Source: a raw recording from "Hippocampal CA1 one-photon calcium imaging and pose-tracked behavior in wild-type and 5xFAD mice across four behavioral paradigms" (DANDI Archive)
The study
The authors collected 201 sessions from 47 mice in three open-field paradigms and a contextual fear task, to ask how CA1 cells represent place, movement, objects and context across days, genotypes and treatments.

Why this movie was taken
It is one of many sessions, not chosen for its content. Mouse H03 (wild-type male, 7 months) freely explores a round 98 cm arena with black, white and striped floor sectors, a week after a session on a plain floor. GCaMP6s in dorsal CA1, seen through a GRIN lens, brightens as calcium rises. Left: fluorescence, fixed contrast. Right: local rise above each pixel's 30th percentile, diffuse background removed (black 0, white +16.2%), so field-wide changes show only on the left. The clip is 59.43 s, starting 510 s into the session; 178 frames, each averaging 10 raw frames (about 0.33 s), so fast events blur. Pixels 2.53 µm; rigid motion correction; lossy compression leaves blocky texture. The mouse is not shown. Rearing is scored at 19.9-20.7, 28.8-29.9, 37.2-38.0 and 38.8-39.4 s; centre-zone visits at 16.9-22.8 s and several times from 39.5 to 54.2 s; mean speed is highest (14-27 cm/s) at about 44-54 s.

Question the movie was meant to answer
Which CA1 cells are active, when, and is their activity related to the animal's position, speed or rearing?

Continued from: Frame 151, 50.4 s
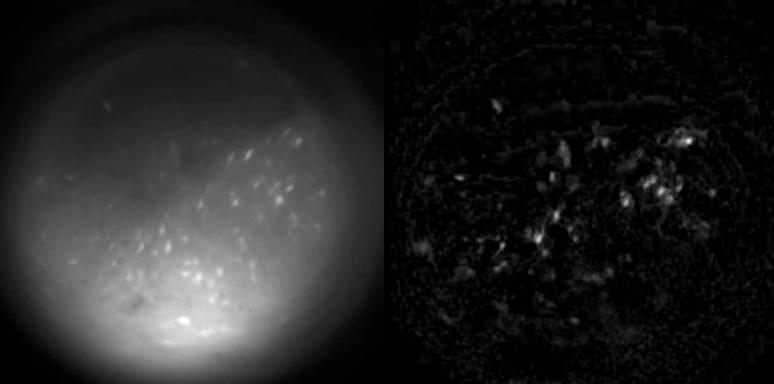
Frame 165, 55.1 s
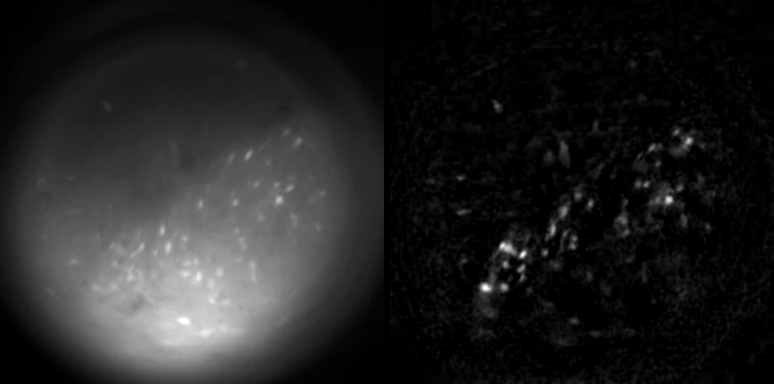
CA1 activity passes from one strongly bursting cell to a group at the band's near end, opposite the far tip, as the fast run finishes. By 51.0 s one soma there is intensely bright, visible even in raw fluorescence, with a trail toward neighbouring band cells. It lies within about 1 µm of the streak-bearing soma that fired at 1.7-2.7 s, and its trail follows the same course, so one cell has almost certainly burst twice, about 49 s apart. The trail loses half its signal within about a second of its peak, while the soma fades gradually until 54.4 s, consistent with dendritic invasion followed by slow somatic clearance. A compact cluster deeper in the band rises at 52.7-53.4 s as this cell declines, so the two turns are staggered during running.

At 53.7-54.1 s, late in a centre visit, a mid-band soma lights up with a slanting streak at the same site as the third soma recruited near the 16.9 s centre entry. It stayed silent during the intervening centre visits, so being in the centre is not enough to fire it; a smaller place field remains possible. Between 54.4 and 55.1 s several cells beyond the burst cell brighten together. Edge rings are weaker by 55.1 s, so shared input is plausible; in other recordings CA1 cells fire together in sharp-wave ripples when animals pause, but this sampling cannot resolve those. The group follows the last centre exit at 54.2 s, but its curved shapes leave a focus shift possible.

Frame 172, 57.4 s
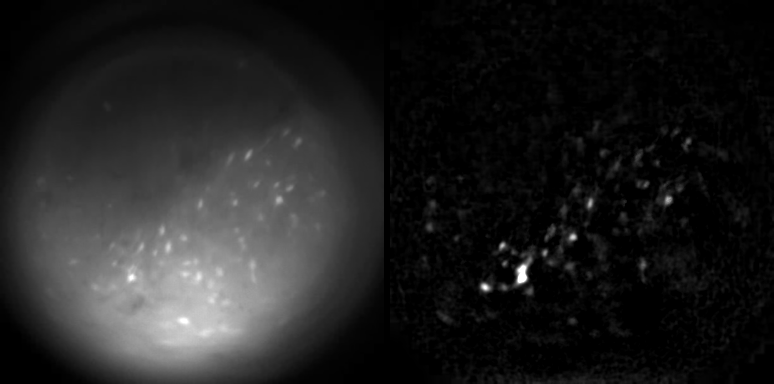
Two touching CA1 cells in the near-end group probably build to a very strong burst while most of the group goes quiet. Two faint adjacent spots at 55.1 s brighten at 55.4 s and merge by 55.7 s into a signal that saturates the display and is obvious in raw fluorescence. The lower, stronger lobe sits exactly where the cell of 11.4 s burst, and the upper lies at or within a few micrometres of the soma that burst at 1.7 and 51.0 s, about 20 µm away. Because those two have fired separately, two cells firing together is the likelier reading, although the lower cell's thick proximal dendrite probably contributes to the upper lobe. A process slants from the pair along the band, probably a dendrite reached by back-propagating spikes. It shortens and dims by 57.4 s while the lower soma barely declines, again fitting faster dendritic clearance.

The curved row of neighbours that lit up earlier fades from about 56 s, but the outermost soma persists, probably through further spikes. These differing time courses argue against a focus shift alone, and suggest shared recruitment followed by cell-specific firing. This burst follows the fastest running and the last centre exit, without a scored rear, so it needs none of them at that moment.

By 57.4 s a compact mid-band soma newly switches on.

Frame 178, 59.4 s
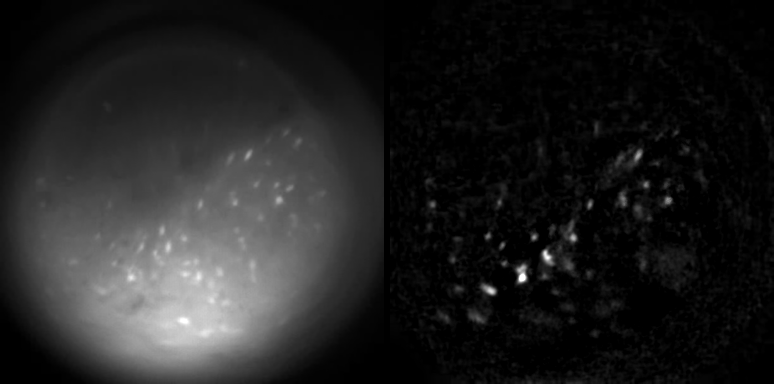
CA1 activity spreads from the strong near-end burst to other band cells as the clip ends. The burst's two lobes diverge, the upper dimming steadily while the lower stays very bright. The upper lobe fades over about two seconds, as somata do here, rather than the one second typical of processes, and its remnant settles on the site of the cell that burst at 51.0 s. This favours two neighbouring cells, though dendrite of the lower one may contribute.

Between 57.8 and 58.1 s a soma farther along the band jumps up, with a diffuse halo probably from dendrites or neighbours. The halo thins while the soma stays raised, consistent with a burst. The compact mid-band soma peaks at 57.8 s and then fades. The outermost near-end soma keeps dimming, and from 58.8 s a cell about 18 µm away brightens beside it, making the signal look elongated; this second site is that of the early streak cell's neighbour at 1.7-5 s, so that cell probably fires again. A far-band soma climbs gradually. A faint diffuse glow appears in the deeper tissue, about 100 µm from the one seen at 41-47 s, so it is a different patch.

No rear or centre visit is scored here. Across the clip, several cells burst more than once, as place cells might on repeated crossings, but timing alone gives no consistent link to rearing, centre visits or speed; testing place tuning needs the mouse's path.

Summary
CA1 pyramidal cells combine CA3 and entorhinal input under local inhibition. When they spike, calcium enters and GCaMP6s brightens, then fades over seconds. Here the cells kept up sparse, shifting activity, with small groups taking turns and no sustained band-wide activation. Several cells burst more than once. A near-end, streak-bearing cell fired at 1.7-2.7 s and again at 51.0 s. A separate neighbour about 20 µm away burst at 11.4 s and 55.4 s, and probably at 29 s. A dark-margin cell fired at 2-3 s and again at 15 s, almost together with a band-edge cell. That band-edge cell alone then gave the strongest burst (37.9-39.0 s), lighting opposite dendrites and taking over six seconds to fade. Other cells burst at 19.8 s, 31.9-32.6 s and, during the fast run, 47.3-47.7 s. Near the end, two touching cells probably fired together from 55.4 s. Some cells, such as a far-tip soma, held a nearly constant signal for many seconds, probably through repeated spiking.

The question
The movie answers this partly. Which cells brightened, and when, is clear for strong events (11.4, 15.4, 32.9, 38.6, 47.7 and 57.4 s) but uncertain for faint spots when lens-edge rings suggest motion (45.0 s). The number of active sites shows no detectable relation to speed, rearing or centre visits (correlations of -0.08, 0.02 and 0.09, no stronger than after shifting the behaviour in time). Single cells agree: the 19.8 s burst began with a faint rise before the rear and did not repeat at the next one, and the band-edge cell burst at 15 s with no rear. A mid-band cell fired near a centre entry (17.1 s) and late in a centre visit (53.7 s), but was essentially silent during the visits between. Position is known only coarsely. The 47.3 s burst rose steeply during a visit to a black sector, and a dark-margin neighbour rose from about 43.5 s on entering the striped sector. Both fit place or floor tuning, but too few crossings are available to show it.

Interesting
1. Probable dendrites cleared calcium before their somata. In raw fluorescence the process of most strong bursts fell to about half within roughly a second of its peak, while the soma usually took about two seconds or longer (11.4-14.4, 15.4-17.5 and 38.6-40.3 s). Faster clearance from thin processes after spikes invade them could explain this; GCaMP6s transients are also slower in soma than dendrites in cortical layer 5 cells [PMC6974354]. I am fairly confident, although one trail (32.9-35.6 s) faded no faster than its soma. Faster, sparsely labelled two-photon imaging would test it.

2. The same cells burst repeatedly, and pairs did not stay together. The dark-margin and band-edge cells fired almost together at 15 s, but the first fired alone at 2-3 s and the second alone at 38 s (compare 3.4, 15.4 and 38.6 s). This suggests coincident but separately tuned inputs rather than a fixed pair, perhaps overlapping place fields. I am very confident of the repeated sites, less so of the cause. Cell extraction aligned with tracking over many crossings would test it.

3. A deep diffuse glow rose from about 41 s and faded by about 48 s, while the mouse was still running fast. The glow near 59 s lies about 100 µm away, so it is not a return of the same signal. Local neuropil or out-of-focus cells could produce such patches. Confidence is low, because focus shift could mimic them. Calcium-independent reference imaging with simultaneous LFP would help.

